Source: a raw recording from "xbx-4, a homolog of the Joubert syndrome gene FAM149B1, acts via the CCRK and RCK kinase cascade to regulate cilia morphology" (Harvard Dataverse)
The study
The authors film GFP-tagged XBX-4 in sensory cilia of live worms, wild type or mutant for dyf-18 (DYF-18 is the worm CCRK kinase), and make kymographs and particle velocity measurements from the movies.

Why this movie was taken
It is one of many recordings of amphid, phasmid and AWA cilia made to look for and measure XBX-4 movement. All deposited recordings are included, also those filed as not moving or discarded, so movement should not be assumed. Here the tail of a dyf-18 mutant is imaged at the phasmid cilia. Grey is XBX-4::GFP, expressed from the xbx-4 promoter (promoter and tag order inferred from the file name); dendrites and tissue autofluorescence may also be visible. Single plane, one channel (488 nm), 0.133 µm per pixel, 284 frames 0.301 s apart, 0 to 85.1 s. No stimulus is recorded; age, immobilisation and body orientation are unknown. Lightly smoothed, fixed contrast with gamma 0.5, no bleach correction; the brightest spots may clip. The stack was probably motion-aligned, so moving black edges and whole-image jumps or rotations can be artefacts.

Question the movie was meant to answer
Where is XBX-4::GFP in the phasmid cilia of a dyf-18 mutant, and does any of it move along them during the recording?

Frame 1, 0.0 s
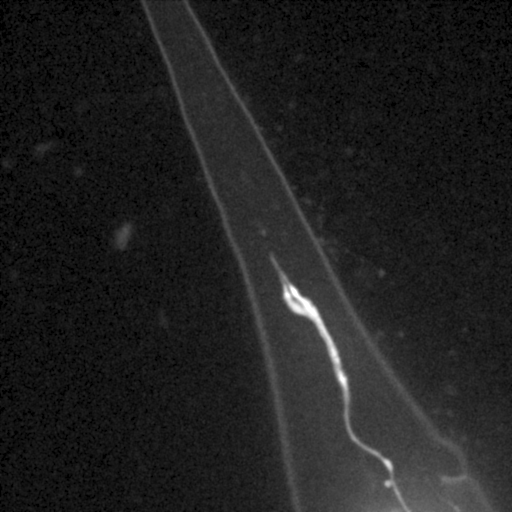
The phasmids are paired chemosensory organs behind the worm's anus. On each side, the PHA and PHB neurons send dendrites toward the tail, and each dendrite ends in a cilium built on microtubules. Intraflagellar transport (IFT) supplies such cilia: kinesin-2 motors carry cargo outward and dynein-2 brings it back, at around a micrometre per second in other work. DYF-18/CCRK belongs to a kinase pathway that restricts ciliary length, and cilia lengthen without it [PMC9391949]. The recording asks where XBX-4 settles in a worm lacking this kinase, and whether any of it travels.

In this mutant, XBX-4::GFP is strongly enriched at the posterior end of one visible phasmid bundle. A fainter dendrite runs past the anus toward the tail tip, carrying a small swelling and a neighbouring spot. XBX-4 then rises sharply into a thick shaft about 13 µm long, which separates into two strands, probably the PHA and PHB endings, with a much dimmer filament beyond. Fork and filament together span roughly 10–11 µm. PHA and PHB cilia are about 8 µm long in other work [PMC11043347], so the fork probably holds the ciliary bases and proximal cilia, the filament is the distal part, and most of the shaft is distal dendrite. No transition-zone marker fixes the boundary. The uneven bright patches could be static accumulations or cargo; one frame cannot show transport.

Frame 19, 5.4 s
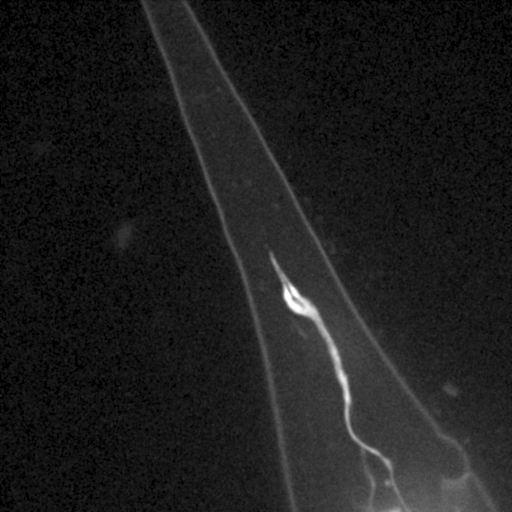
The phasmid bundle keeps its XBX-4 layout, and the main change is probably in which depth of the tail is in focus. It comes in two abrupt steps. At about 2.4 s a second faint process appears anterior to the bend and meets the first, the distal filament and anterior shaft brighten, the swelling and neighbouring spot dim, and particles outside the worm change focus too. Between about 3.3 and 3.9 s the swelling dims again, the shaft next to the fork loses about a quarter of its signal and the fork dims, while the filament holds steady and a faint streak beside the fork becomes clearer. Changes this sudden in unrelated structures, together with a sharpening cuticle outline, argue against XBX-4 being delivered or released.

The new process is probably the partner dendrite, so PHA and PHB may approach separately and run together into the thick shaft. That fits the two-strand reading, though the process could merely cross at another depth. The filament's earlier dimness was partly focal and not simply a lack of XBX-4.

The bright patches stay put before the first step, and the redistribution near the shaft's anterior end coincides with it. I see no convincing XBX-4 travel yet, but faint, fast IFT particles could be hidden in this bright signal.

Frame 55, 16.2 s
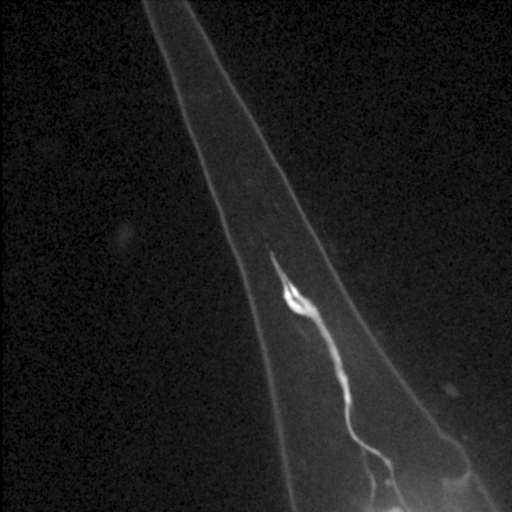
XBX-4 stays essentially where it was for these eleven seconds, so the mutant endings hold a stable standing pool. The forked posterior end, the filament beyond it and the uneven patches along the shaft keep their positions. Slight dimming of the fork is probably bleaching or focus, since no neighbouring part brightens to suggest transfer. Both anterior processes also persist, which supports two stable dendrites converging.

XBX-4 is therefore concentrated around the probable ciliary bases and proximal cilia while also filling the distal dendrite. In other work, IFT motors and cargo wait as a freely diffusing pool on the dendritic side of the PHA and PHB ciliary base before joining trains [PMC11043347], so a strong signal there could include such a reserve.

A steady pool does not exclude transport. Molecules may exchange without changing the pattern. No distinct particle track crosses the fork or filament from one 0.3 s step to the next, but faint IFT trains could be lost in the filament's flicker.

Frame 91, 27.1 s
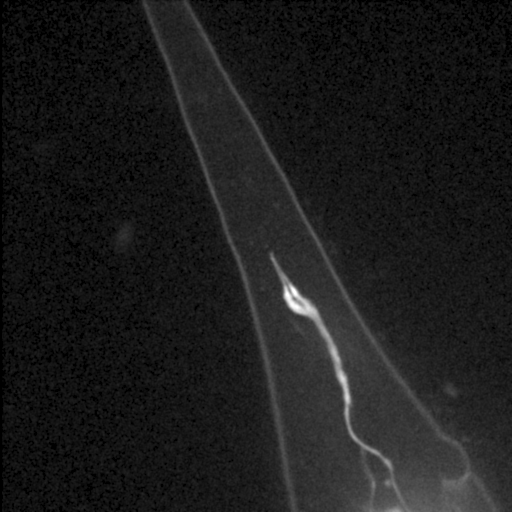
XBX-4 stays where it was for another eleven seconds, so the mutant endings still hold a steady pool. The fork, the tapering filament beyond it and the patches along the probable distal dendrite keep their positions and relative brightness. The filament neither lengthens nor retracts visibly, and both anterior processes and the small spot beside one of them remain in place.

This makes a large one-way shift of XBX-4 unlikely on this timescale: sustained net delivery should brighten the filament, and net removal should drain the fork, yet neither happens. Either most XBX-4 is retained near the ciliary base and proximal cilium, or arrivals and departures balance; the frames cannot separate these. The patches also look increasingly like fixed enrichments or overlap of the two neurites than travelling cargo. Faint IFT particles passing between these moments remain possible, so the loss of DYF-18 cannot yet be said to stop XBX-4 transport.

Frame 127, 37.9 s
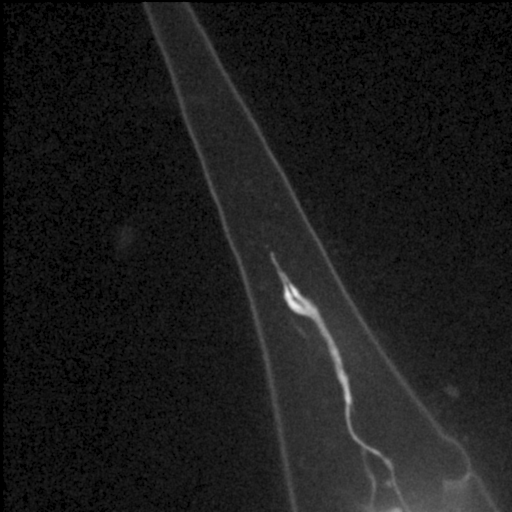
The phasmid endings keep the same XBX-4 layout for another eleven seconds, with no net movement of the protein along them. The fork, the filament and the shaft patches hold their places, and the filament tip also stays put, so the ciliary ends show no visible growth or shortening. The fork and shaft dim by roughly a fifth, while the nearby cuticle does not dim with them toward the end. The filament does not gain what they lose, so slow bleaching plus a small change in depth is likelier than XBX-4 leaving the pool.

The fork's two strands narrow and draw together into the filament. That fits PHA and PHB cilia entering the shared channel that phasmid sheath and socket cells are known to form, though the two tips are not resolved here.

A faint streak beside the fork, present earlier and about as clear now, stays in place. It is probably an out-of-focus neurite, perhaps from the opposite phasmid, rather than XBX-4 leaving this one. Bidirectional IFT hidden by the bright standing pool remains possible.

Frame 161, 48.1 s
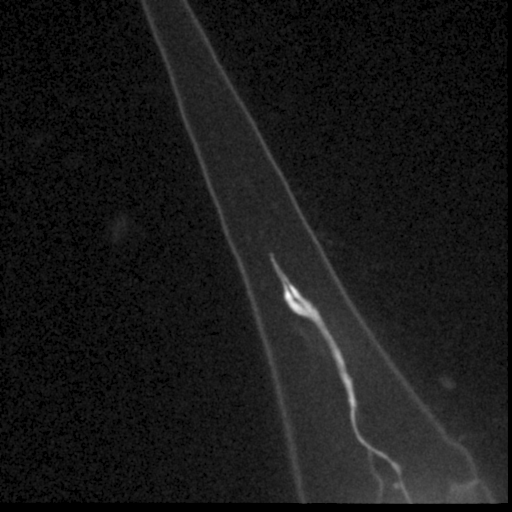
The tail makes a small movement near the end of this interval, and XBX-4 rides with the phasmid endings rather than moving along them. Until about 45 s, little changes. By 48.1 s the anus and both anterior dendrites lie slightly farther from the fork, and the probable distal dendrite is a little straighter. Alignment holds the fork nearly fixed, but particles outside the worm shift the opposite way to the anterior dendrites. That fits real movement, probably a weak body-wall muscle contraction or relaxation that pulls and slightly bends the tail, although a small depth change could contribute.

The shaft patches shift with the dendrite, as expected for XBX-4 held in the neurite or for overlap of the two neurites. The fork keeps its two strands and the filament its length, so this mild strain does not visibly redistribute XBX-4. The streak beside the fork blurs, probably through defocus. Displacements measured across this movement could be mistaken for slow transport; no independent XBX-4 travel is evident.

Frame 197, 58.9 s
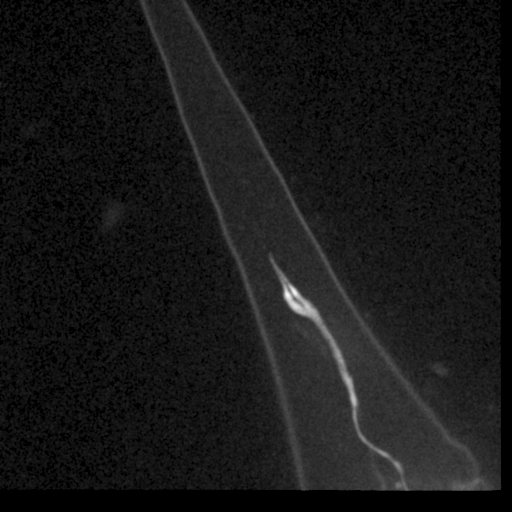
The tail slides toward the head, carrying its phasmid endings with it, while XBX-4 keeps its distribution within them. Relative to the particles outside the worm, the tail moves about 2 µm in this interval. Roughly 1.4 µm of that comes by 52 s; it then slows about fivefold but keeps creeping. Those particles hold station with the recorded field's edges, so it is the worm that moves. Because the anus and dendrites keep nearly the same spacing from the fork, this looks like the whole tail following the earlier pull, probably from weak muscle activity or slippage in its mount, with little further stretching and only a slight extra bend.

The fork's two strands, the filament tip and the shaft patches stay in register with the neurites, so this XBX-4 is carried by tissue rather than moving along cilia. The second anterior process fades and the anal region softens together, most likely as they leave focus, not because XBX-4 drains from that dendrite. The standing pool therefore persists through the movement, but brief, faint IFT within it is still not excluded.

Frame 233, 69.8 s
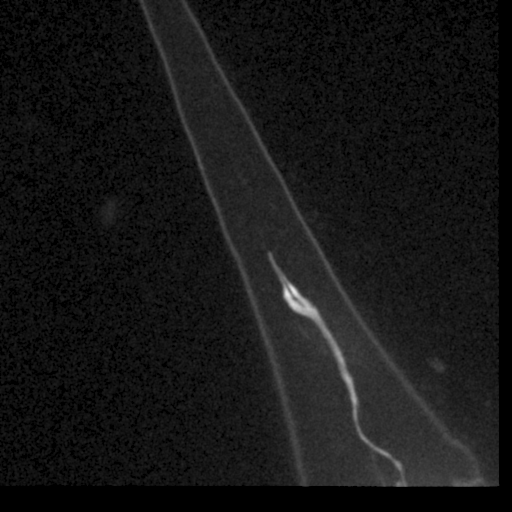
The phasmid endings keep the same XBX-4 layout while the tail creeps about 0.6 µm farther toward the head, much more slowly than in the movement before 52 s. Particles outside the worm fall slightly behind the tail, together with the field's edges, so the whole tail is moving. The anal region and dendrite hold their spacing from the fork, which suggests passive settling or residual muscle relaxation rather than new stretching.

The distal filament dims at first, then recovers by about 15% between 68 and 69.8 s, the one change that could suggest XBX-4 delivery to the ciliary tips. However, the separate streak beside the fork also strengthens slightly at that moment, so a small focal shift is more likely. The filament does not clearly lengthen, and no bright patch advances from fork to tip. This dyf-18 mutant therefore still shows a persistent pool near the probable ciliary base, without a distinct XBX-4 track, though fast, faint IFT remains unexcluded.

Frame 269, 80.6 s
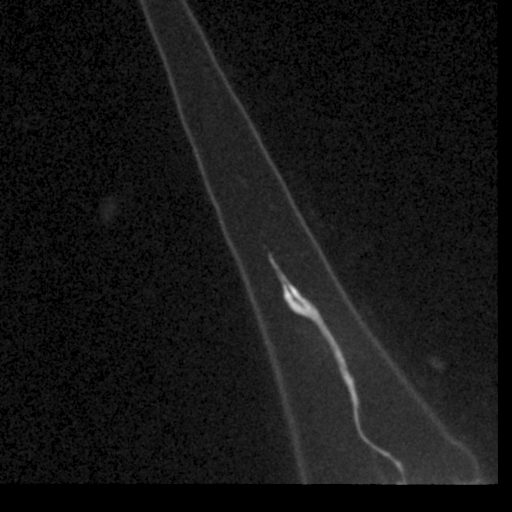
The phasmid endings still hold the same XBX-4 pool, and no distinct particle advances along them from one moment to the next. The two strands of the fork, their taper into the filament and the shaft patches stay in register, while the tail creeps only about 0.3 µm farther toward the head relative to the particles outside, slower still than before.

The filament's distal part is fainter at 80.6 s, and the streak beside the fork fades as well, so the earlier strengthening has largely reversed together with a separate structure. That supports focus, rather than XBX-4 delivery and removal. A barely visible speck lies about 1 µm beyond the filament tip, as it has since the first seconds of the recording, so it is not new ciliary growth. It could be a fixed granule in the tail tissue or a bit of the ciliary tip lying at another depth.

In this dyf-18 mutant, XBX-4 therefore stays concentrated around the probable ciliary base and proximal cilium for about 80 s. Retention or balanced exchange could both maintain it.

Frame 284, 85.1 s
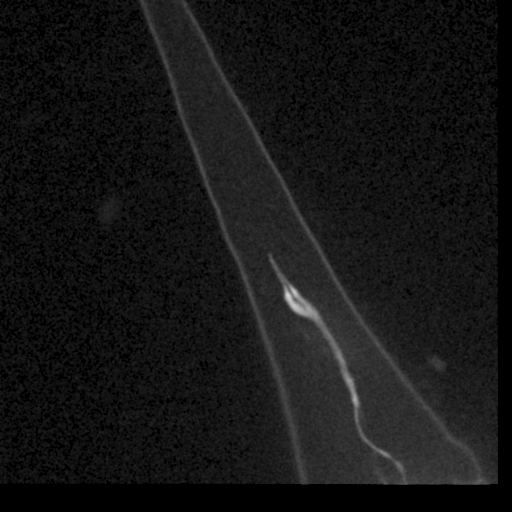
The phasmid endings finish the recording with the same XBX-4 layout, but the plane of focus probably jumps once more. Between about 81.3 and 82.2 s the fork loses about a quarter of its signal, and the shaft next to it about a third. The streak beside the fork nearly doubles in contrast, the second anterior process holds or gains slightly, and the cuticle is unchanged. Bleaching is too gradual for this, and export should brighten the filament, which instead dims a little. The two-strand fork, the taper into the filament and the shaft patches all keep their places afterwards. The speck beyond the filament tip stays put too and only grows fainter.

Over 85 s, then, this dyf-18 mutant keeps XBX-4 concentrated around the probable ciliary base and proximal cilium, with less in the distal filament. No single XBX-4 particle can be followed at the 0.3 s frame interval. The filament's flicker leans weakly toward the base at about 1 µm/s, a speed IFT could produce, but its direction is not reliable enough to call it transport. Stable retention or balanced exchange could sustain the pool, and this recording alone cannot attribute either the pattern or the lack of distinct tracks to losing DYF-18.

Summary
The PHA and PHB neurons end in cilia that depend on intraflagellar transport (IFT), in which kinesin-2 and dynein-2 move cargo along microtubules. In this dyf-18 mutant, XBX-4::GFP fills the dendrites and is strongest in the distal dendrite and a two-strand fork, probably the ciliary base and proximal cilia. Much less reaches a thin posterior filament about 5 µm long.

Two abrupt focus steps, at about 2.4 s and 3.3–3.9 s, revealed a second anterior process, probably the partner dendrite, and dimmed the swelling and the shaft near the fork. The layout then held. From about 45 s the tail stretched and bent slightly and slid toward the head, about 2.7 µm by 52 s and 4.2 µm by the end, carrying the pool with it. The filament brightened briefly at 68–70 s and faded by 80.6 s along with a separate streak, again suggesting focus. Another focus step at 81.3–82.2 s dimmed the fork and shaft. A speck beyond the filament tip persisted throughout, so it was not ciliary growth. Stable retention or balanced exchange could maintain the pool.

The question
The movie answers the question partly. It answers location fairly well: at 0.0, 16.2, 48.1, 69.8 and 85.1 s, XBX-4 is concentrated in the fork and adjoining shaft, with less in the filament and anterior dendrites. The ciliary boundary is inferred, because no transition-zone marker is present; PHA and PHB cilia about 8 µm long in other work [PMC11043347] would place the base within the fork. On movement, no individual XBX-4 track is resolved in kymographs of every frame, and the displacements from 45 s on are tissue motion. Flicker in the filament leans toward the base at about 1.3 µm/s, which neighbouring tissue and cuticle do not show. That hints at faint IFT, but the direction is not statistically secure. Regular tip-directed particles carrying a tenth of the filament's local brightness, about one every 2.5 s, would probably have been detected; fainter or rarer ones, or any hidden in the bright fork, would not. Two wild-type recordings also show a bright probable base and a dimmer cilium, so that pattern alone cannot be attributed to losing DYF-18.

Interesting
1. XBX-4 rises steeply along the distal dendrite rather than only at the cilium. This could reflect delivery outpacing ciliary entry, overexpression, or two neurites overlapping. The rise is clear; its cause is uncertain. Endogenous tagging, a transition-zone marker and single-neuron labelling would separate these.

2. XBX-4 drops sharply between fork and filament throughout. It could be restricted to the base and proximal cilium, or the filament could simply be thinner or contain fewer cilia. I am moderately confident in the drop, since focus alters filament brightness; wild type shows a drop too, so any effect of DYF-18 would be one of degree. Ratio imaging against a membrane or tubulin marker in z-stacks, with wild type, would test it.

3. The two strands bow apart before converging. They could be swollen or bent proximal cilia, which would suggest altered ciliary structure, or normal separation before the shared sheath–socket channel. I am confident in the shape but not in any defect. Membrane-labelled PHA and PHB in wild type, mutant and dyf-18 rescue, plus electron microscopy, would distinguish these.

